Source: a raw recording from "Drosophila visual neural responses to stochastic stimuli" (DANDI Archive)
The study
The authors image neurons of the motion-detection circuit in the optic lobe of living Drosophila during visual stimulation. They alter ion channel expression in single cell types to ask how the timing of excitatory and inhibitory inputs sets the speed tuning of motion detection. Mi1 is an excitatory medulla input to the direction-selective T4 cells.

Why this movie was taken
It is one recording of many, collected to measure visual responses of circuit neurons in control and manipulated flies; it was not chosen for what it shows. This female carries a dominant-negative eag potassium channel in Mi1. Mi1 neurons express GCaMP6f (brighter when calcium rises), imaged by two-photon at 930 nm. One fluorescence panel, 195 frames, 0 to 59.69 s, about 0.31 s apart; each averages 4 raw frames (949-1728 of 10105), so faster changes are blurred. Times assume 13 Hz (the series header says 3 Hz, taken to be an error). The stimulus during the clip is not stored; horizontal stripes or uniform flicker are probably stray stimulus light. Frames appear already motion-corrected, so black margins and jumps can occur. 1 px smoothing, fixed contrast, gamma 0.9, enlarged 2x; scale not recorded; view may be rotated or mirrored.

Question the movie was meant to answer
Does Mi1 calcium signal change over time in this fly, and if so, where and how quickly?

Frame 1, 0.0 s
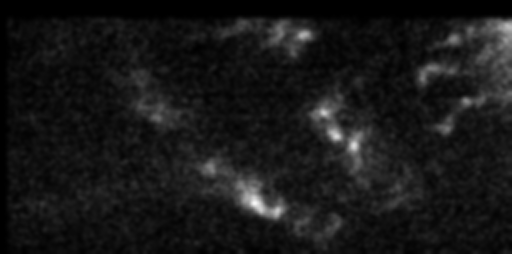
Mi1 neurons carry brightness-increase signals through the fly's motion circuit. From other work, each medulla column holds one Mi1 cell, which branches mainly in layers M1, M5 and M9-M10. The lamina neuron L1 hyperpolarizes when light rises and releases less glutamate. That relieves inhibition through glutamate-gated chloride channels, so Mi1 depolarizes, calcium enters and its terminals release acetylcholine onto T4 dendrites in M10. T4 compares this excitation with differently timed inputs from neighbouring columns to extract direction. The Eag channel passes potassium out of depolarized cells; the dominant-negative subunit should weaken that current and probably alter how quickly Mi1 responses rise or decay. With no control fly here, this recording alone cannot show that effect.

In this frame, GCaMP6f picks out Mi1 processes as two roughly parallel, broken bands of compact swellings, probably arbors of neighbouring columns stacked within two medulla layers, though their identity is uncertain. Further branches lie in separate clusters beyond them. The patches differ in brightness, with the strongest in short stretches of each band, but one frame cannot separate high calcium from more indicator, denser neurites or better focus. This is therefore a starting level, neither proven rest nor an evoked response.

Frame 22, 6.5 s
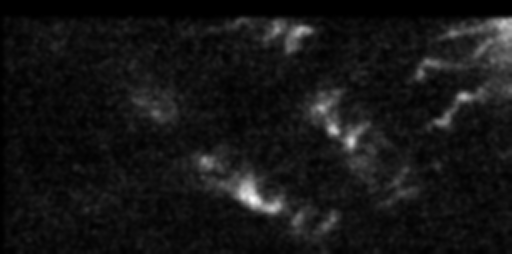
Mi1 arbors brighten slightly and then dim together over these 6.5 s, with no change passing from one column to the next. Both bands and the outlying neurites are brighter at 1.2-2.2 s than at the start. By 5.5-6.2 s the strongest terminal of the longer band is about a fifth dimmer than at that early maximum and the branch-point swelling of the shorter band nearly a third dimmer; both recover only partly by 6.5 s. Neighbouring branches blur and sharpen over the same period, and the outlying neurites stand out crisply at 6.5 s, so small brain movement through the focal plane probably explains much of this. Those neurites also belong to Mi1, however, so their shared fading does not exclude a fall in calcium.

Horizontal stripes cross the cell-free background from about 3.1 s, so the screen probably changed before the dimming. In other flies, Mi1 answers a long full-field flash with a calcium transient followed by a sustained plateau (PMC13211874), while driving its inhibitory input L1 lowers Mi1 calcium (PMC6079023). A stimulus-driven fall is therefore possible, but one episode cannot separate it from defocus. The same terminals stay brightest in both bands, which more likely reflects dense neurites or indicator than a passing response, and nothing here yet bears on the weakened Eag current.

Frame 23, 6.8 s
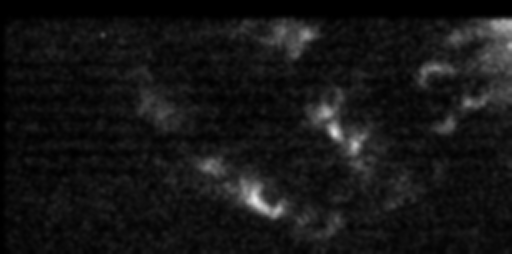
The brain probably shifted within this 0.3 s, carrying different parts of the Mi1 arbors into focus, with no clear rise in calcium. In the outlying cluster, one thin neurite shortens to a hook and another breaks into separate pieces. The brightest terminal of the longer band narrows and its end turns up more sharply, while swellings farther along that band fade. Calcium entry or clearance would change the brightness of a neurite but leave its outline; simultaneous reshaping in separate clusters instead fits tissue movement, perhaps driven by muscle or gut contractions as in other live fly preparations.

The background stripes, probably stray stimulus light, have been present since about 3.1 s and merely look stronger here, so this step does not mark a new screen change. The terminals show no shared increase and remain dimmer than in the first seconds. Mi1 may be receiving no effective brightening, or the defocus could hide a modest response.

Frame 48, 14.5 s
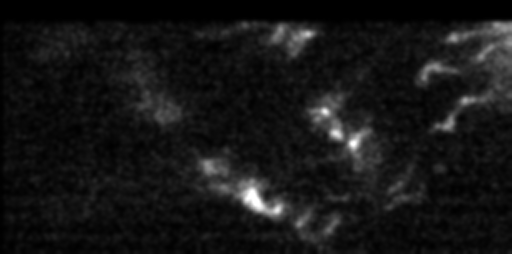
Mi1 arbors regain focus and both bands brighten gradually after the background stripes vanish at about 8.1 s. Averaged over 9.8-10.8 s, the strongest terminal of the longer band is roughly a quarter brighter than at 6.8-8.0 s and the branch-point swelling of the shorter band roughly a fifth brighter. A screen change that relieves L1 inhibition could raise Mi1 calcium this slowly across columns. However, the hooked and kinked neurites brighten by a similar fraction, and the neurite that had split into pieces is continuous again by 9.2 s, so returning focus is at least as likely.

The strongest terminal also swings more quickly: it is bright at 10.5 s, weaker at 12.0 s, bright at 13.2 s, weak at 13.8 s and bright again at 14.5 s. At 10.5 s, two swellings in the shorter band are instead dimmer and more diffuse than just before. Separate columns could have received different local light histories, but the swellings also change outline, so shifting depth explains these swings more simply. Stripes return at 13.2 s without an immediate shared change. No signal spreads along a band, and the fluctuations cannot be assigned to weakened Eag current.

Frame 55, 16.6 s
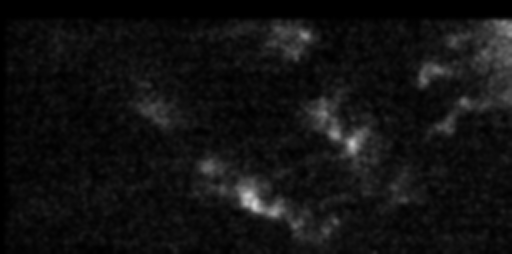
Mi1 arbors in both bands dim together over about 1.5 s, a second shared decline after the one near 6 s, and again while stripes cross the background. The strongest terminal of the longer band and the swellings of the shorter band are bright to 15.4 s; by 16.0 s the strongest terminal has lost about a third of its signal and stays low to 16.6 s.

Falling calcium may contribute: at 16.0 s the strongest terminal keeps nearly the curved outline it had at 15.1 s yet is dimmer, while the hooked neurite still shows its full outline and has faded less. Darkening could do this, since L1 would release more glutamate and inhibit Mi1 while pumps and exchangers clear calcium. The faint patch at the end of the longer band and the diffuse glow beside the outlying cluster fade by a similar fraction, so the fall reaches most of the labelled tissue. That is compatible with a shared loss of calcium, but also with the brain shifting in depth, because thin neurites blur at 16.3-16.6 s. This shared timing weakens the earlier idea of a private fluctuation in one terminal, and no evoked rise is seen.

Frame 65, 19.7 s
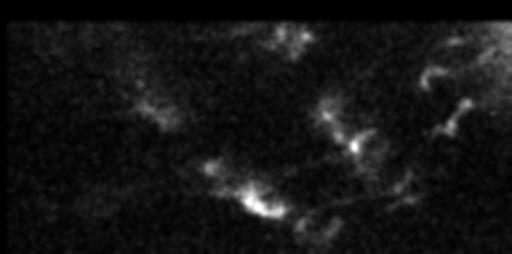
Mi1 terminals in both bands recover from the earlier dimming and end brighter, and a calcium rise may add to the return of focus. They are partly back by 17.8 s and dim again at 18.2-18.5 s. The strongest terminal of the longer band then climbs by more than half, reaching 19.7 s as one of its brightest moments so far. Between 17.2 and 19.1 s that terminal, the branch-point swelling of the shorter band and the hooked neurite in the outlying cluster all brighten. The branch point gains most, but the hooked neurite gains at least as much as the strongest terminal, so it does not serve as a steady reference. At 19.7 s a thin neurite linking the longer band to the branches beyond it becomes visible, so some depth shift continues.

Background stripes are last seen at 18.2 s and the climb starts by 18.8 s. A rise also followed when stripes vanished near 8.1 s. If they mark stimulus light, L1-driven disinhibition of Mi1 could follow a screen change, but the stripes do not give local contrast or its sign. The response remains tentative, since movement tied to the same screen change would look similar.

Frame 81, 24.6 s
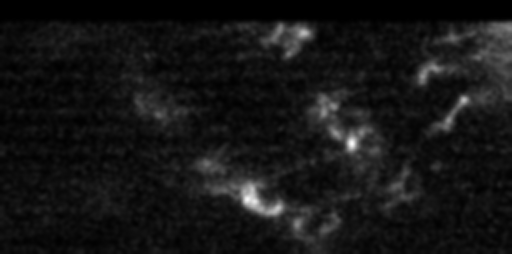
Mi1 signal peaks at about 20.0-20.6 s, some 2 s after the stripes vanished, and then falls back rather than holding a plateau. The strongest terminal of the longer band loses about a fifth of its signal by 21.8-22.8 s. The branch-point swelling of the shorter band stays high to 21.5 s and has one more bright moment at 23.1 s before weakening. By 24.6 s both are clearly below the peak, while the kinked neurite in the outlying cluster stays crisp, so general defocus alone is a poor explanation. The strongest terminal also looks thinner, however, and swellings in the shorter band change shape, so a depth shift could contribute.

A rise over 1-2 s followed by a partial decline is compatible with Mi1's known transient and sustained plateau in response to long flashes (PMC13211874). In a control fly of the same study, Mi1 likewise rises within about a second and stays elevated for several seconds, though far more strongly. Stripes return at 23.4 s, so they have now alternated about 5 s on and 5 s off, with onsets near 3, 13 and 23 s. Mi1 terminals have repeatedly brightened after stripes vanished and weakened while they were present. That is a possible stimulus rhythm, but movement following it could produce the same pattern.

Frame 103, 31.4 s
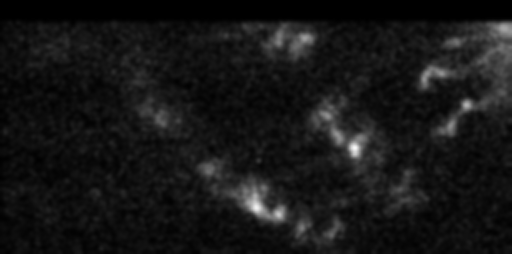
Mi1 terminals fall to their lowest level so far and then recover within about 2 s, so no lasting calcium decline sets in. After a brief dip at 25.8 s and recovery by 27.1 s, the strongest terminal of the longer band and two swellings of the shorter band drop by about a third between 27.7 and 28.9 s. The branches beyond the bands and the kinked neurite stay near or above their average, while the branch-point swelling and hooked neurite fall less. Local calcium clearance could spare some arbors, but a depth shift that favours one part of the tissue over another would too.

Both bands recover from 29.2-29.5 s and are bright by 30.2-30.8 s, together with the hooked neurite. Stripes were last seen at 28.0 s, so terminals again brighten about 1 s after they vanish. This supports the possible stimulus rhythm without telling calcium from stimulus-linked movement. Brightness at 26.8 s, inside a stripe period, shows that faster swings are superimposed.

At 27.1 s a thin process continues from the branches beyond the bands to the kinked outlying neurite. Mi1's main process is known to cross medulla layers, so these pieces, with the process from the longer band to the same branches, probably trace one columnar shaft.

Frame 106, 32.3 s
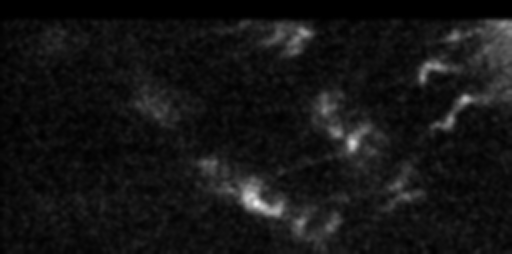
Mi1 calcium shows no clear rise or fall over this 0.9 s; the brain probably shifts back and forth in depth, so the optical section cuts different parts of the arbors. A thin neurite between the two bands appears at 31.7 s, is nearly lost at 32.0 s and is visible again at 32.3 s. The branches beyond the bands sharpen and blur in step with it, and the kinked neurite in the outlying cluster regains its fine tip. The strongest terminal of the longer band recovers its curved outline and the branch-point swelling of the shorter band ends slightly dimmer, so neighbouring arbors share no calcium trend.

The linking neurite runs across the bands rather than along them. Mi1's main process is known to cross medulla layers and join its arbors, so this is probably part of such a shaft. It modestly supports reading the bands as separate layers, although continuity within one cell is not resolved.

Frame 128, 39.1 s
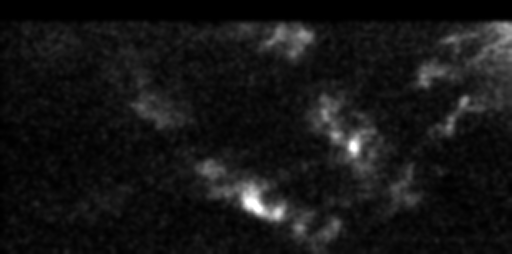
Mi1 terminals fluctuate without a clear net calcium gain in this interval, on top of continued depth shifts. The strongest terminal of the longer band is bright at 33.5 s, dim at 35.7 s and recovered by 36.9 s. At 37.2-38.2 s it is about as bright as at 32.3-33.2 s, although single frames such as 32.3 and 37.8 s differ more. The branch-point swelling of the shorter band is somewhat brighter at the later time, but so is the kinked outlying neurite, which leaves depth as a likely cause. At 35.7 s the process running from the longer band toward the branches beyond it is clearly in view, so that dip fits a change of plane better than calcium clearance.

Stripes cross the background from 33.2 to 38.2 s, continuing the 5 s alternation. Mi1 does not repeat its earlier decline toward the end of a stripe period here: the terminals are near average at 36.9-38.2 s. They dip briefly at 38.5 s, as the stripes vanish and the hooked neurite nearly disappears, and are bright by 39.1 s. This cycle weakens the proposed stimulus rhythm, though the brightening just after the stripes end is repeated.

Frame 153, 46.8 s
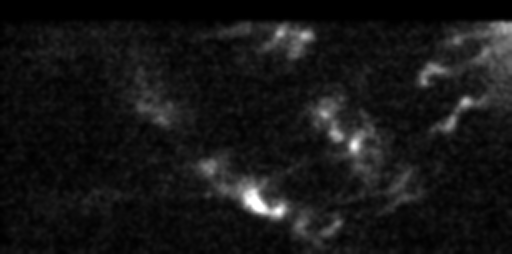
Mi1 signal in the strongest terminal of the longer band climbs to its highest sustained level so far, after a brief dip that was probably movement. Both bands dim and soften at 40.0-40.3 s while the hooked neurite in the outlying cluster blurs with them. The terminals are already back by 40.6-40.9 s, and the neurite linking the bands and other outlying branches are visible at 40.9 s, so this dip fits tissue movement better than calcium clearing and re-entering many columns.

From 40.6 to 46.8 s the strongest terminal averages about 15-20% above its usual level, with a maximum near 44.6-45.5 s and single-frame drops at 43.4 and 45.8 s. The branch-point swelling rises less, by under a tenth at the end. Mi1 can sustain calcium for seconds in light (PMC13211874), so a slow gain in one column is possible. Its outline is largely preserved, but a slow drift that centres this terminal in the focal plane would also favour it over its neighbours, and display saturation hides part of its change. Stripes return at 43.4 s and the terminal stays bright through them, so this gain does not follow the 5 s alternation.

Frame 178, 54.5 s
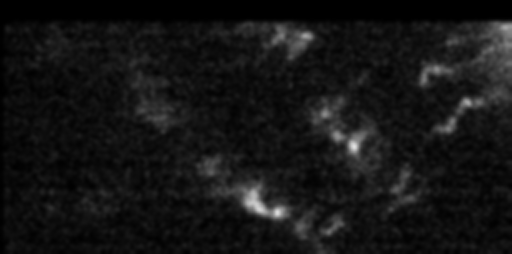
Mi1 terminals show one short dip and then a steeper fall at the end of this interval. They stay bright to 48.0 s, when the stripes vanish, and drop by about a third at 48.6-48.9 s. The hooked neurite, the faint patch and the far swellings fade with them and fine branches beyond the bands lose definition. By 49.5-50.2 s the strongest terminal of the longer band is as bright as before. After another partial softening near 51.1 s, both bands and the outlying neurites are bright and crisp at 52.0-53.2 s. The shared blur and quick return fit brain movement, with no lasting calcium change needed.

From 53.2 to 54.5 s, after stripes return at 53.2 s, the strongest terminal falls by more than a third and the branch-point swelling by about a quarter. Calcium clearance in Mi1, perhaps with renewed glutamatergic inhibition from L1, could do this over a second, and the hooked and kinked neurites keep crisp outlines. But those neurites also lose about a quarter to a third of their brightness, the strongest terminal looks thinner and a fine linking neurite disappears, so a depth change remains as likely. Because all these neurites belong to Mi1, their shared fading cannot decide between the two.

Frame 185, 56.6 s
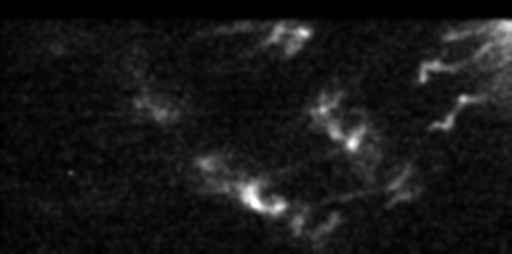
Mi1 signal stays lower than it was at 51.4-53.2 s, although the sharpest part of the dimming noted at 54.5 s reverses within 0.3 s. The strongest terminal of the longer band is brighter by 54.8 s, but it also broadens while the hooked neurite blurs, so a return to a different depth probably contributes. Over 54.5-56.6 s this terminal and the branch-point swelling of the shorter band average roughly a sixth to a fifth below the preceding level. Stripes cross the background throughout, so a modest calcium fall of the kind suspected in earlier stripe periods is possible. The outlying neurites average about a sixth lower too, which leaves depth as an alternative. Both bands dim again at 55.7-56.0 s together with the outlying neurites.

The better candidate for brief calcium entry is 56.3 s, when the strongest terminal and the branch-point swelling brighten while the kinked neurite softens and the branches beyond the bands fade. GCaMP6f can rise that fast, but different arbors could also be coming into focus. By 56.6 s the terminals stay bright, the outlying neurites sharpen, and a thin process joins the longer band to the branches beyond it. At 35.7 s that process appeared with dim terminals, so its visibility does not fix a single depth, and an evoked response remains unproven.

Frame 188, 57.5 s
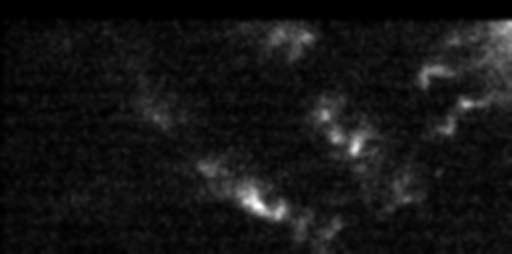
Mi1 calcium shows no clear lasting change, and the possible calcium entry at 56.3 s does not build further. Both bands dim within 0.3 s, by 56.9 s, as the process joining the longer band to the branches beyond it disappears and the outlying neurites soften. GCaMP6f could lose part of its signal that fast, but the lost process and simultaneous fading in separate clusters fit a depth shift better.

The terminals partly recover by 57.5 s. The branch-point swelling of the shorter band is compact and bright again, now separated from its neighbour, while the strongest terminal of the longer band stays slightly dimmer than at 56.6 s. The arbors have also moved slightly in the same direction, the hooked neurite has thickened and the kinked one has lost its fine tip, which supports tissue movement. Stripes persist through the whole interval, so this dip and recovery do not follow a switch in the 5 s alternation. They also show that swings as large as the suspected stimulus rhythm occur within a single stripe period.

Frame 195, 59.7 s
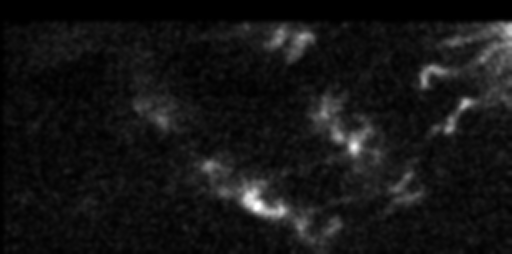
Mi1 calcium shows no clear net change over these last 2 s, while the brain probably keeps shifting in depth. The strongest terminal of the longer band and the branch-point swelling of the shorter band end about as bright as they began. Both soften at 59.4 s as the hooked neurite nearly dissolves, and all three sharpen by 59.7 s, too coordinated a reshaping for calcium clearing and re-entering. Since such swings arise within one 0.3 s step, the one-frame candidate rise at 56.3 s now looks weaker.

At 58.5 s two thin neurites cross from the longer band, one toward the branch-point swelling and one toward the branches beyond it. They run nearly parallel, and at 58.8 s the second continues to the kinked neurite, as Mi1 shafts of neighbouring columns would, though single cells remain unresolved. Stripes are last seen at 58.2 s and the terminals change little in the roughly 1.2 s that remain, too short to judge a rise that earlier took 1-2 s.

Across the recording, terminals tended to dim late in a stripe period and brighten after it, but not in every cycle, and arbor outlines and position shift with the same rhythm. This gives no secure evoked Mi1 response and cannot test how weakened Eag current alters Mi1 timing.

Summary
Mi1 neurons relay brightening from L1 to T4. In other work, light reduces L1's glutamate release, which frees Mi1 from glutamate-gated chloride inhibition; calcium enters and Mi1 excites T4. Mi1 answers 5 s full-field flashes with a transient and then a sustained plateau (PMC13211874). Dominant-negative Eag should weaken a repolarizing potassium current.

Here, Mi1 arbors form two broken bands, probably two medulla layers. The same terminals stay brightest throughout, with no wave along a band. Background stripes alternate 5 s on and 5 s off, with onsets near 3, 13, 23, 33, 43 and 53 s, which probably reveals the stimulus cycle. Both bands dim at 5.5-8.0, 16.0-18.5 and 27.7-28.9 s, late in or just after stripe periods, and brighten afterwards, most clearly at 18.8-20.6 s. The pattern fails in the periods starting near 33 and 43 s. The strongest terminal is instead about a fifth above its average at 43.1-46.8 s, dips at 48.6-48.9 s, recovers by 49.5 s and falls after 53.2 s. Outlying neurites often blur or reshape in step, so brain movement in depth probably causes much of this.

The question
The movie answers only partly. GCaMP6f brightness in Mi1 does change, on two time scales: swings within 0.3-1 s, mostly with reshaping of the arbors, and a weak rhythm at the 10 s stripe cycle. That rhythm is about ±8% in the strongest terminal of the longer band, ±6% in the branch-point swelling of the shorter one and ±14% in the faint patch at the end of the longer band. It is only moderately unlikely by chance for the two terminals, and the outlines and position of the arbors shift at the same rhythm, so movement linked to the stimulus could produce it. The best candidate responses are the 18.8-20.6 s rise and the 53.2-54.5 s fall. Responses are plain elsewhere in this study: one control fly and two others with the same Eag manipulation show rhythms of about ±35%. Another control shows none clearly, so the weak rhythm here cannot be assigned to Eag. Averaging, near-saturation and the unknown stimulus could hide responses.

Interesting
1. Neighbouring Mi1 terminals differ persistently in brightness. Columns could differ in resting calcium, indicator level or neurite density; I cannot choose between them. A calcium-independent red marker in Mi1, imaged in darkness and compared with control flies, would separate these.

2. Two swellings in the shorter band are about a fifth to a third dimmer in the last 5 s than in the first 5 s, while the branch-point swelling is unchanged. The branches beyond the bands become about half brighter, mostly by 30 s. Opposite changes in neighbouring arbors favour slow tissue drift; a local calcium decline is possible but weakly supported. Fast volume imaging with the red marker would decide.

3. Nearly parallel thin processes cross from the longer band at 58.5 s, and the one reaching the branches beyond the bands continues to the kinked outlying neurite at 27.1 and 58.8 s. Control flies show similar shafts between dense Mi1 layers, so these are probably Mi1 shafts, and the branches beyond probably belong to the shorter band's layer. If so, calcium could be compared between arbors of one cell, asking whether weakened Eag acts differently along it. Sparse labelling, a depth stack and flashes with recorded timing would test this.

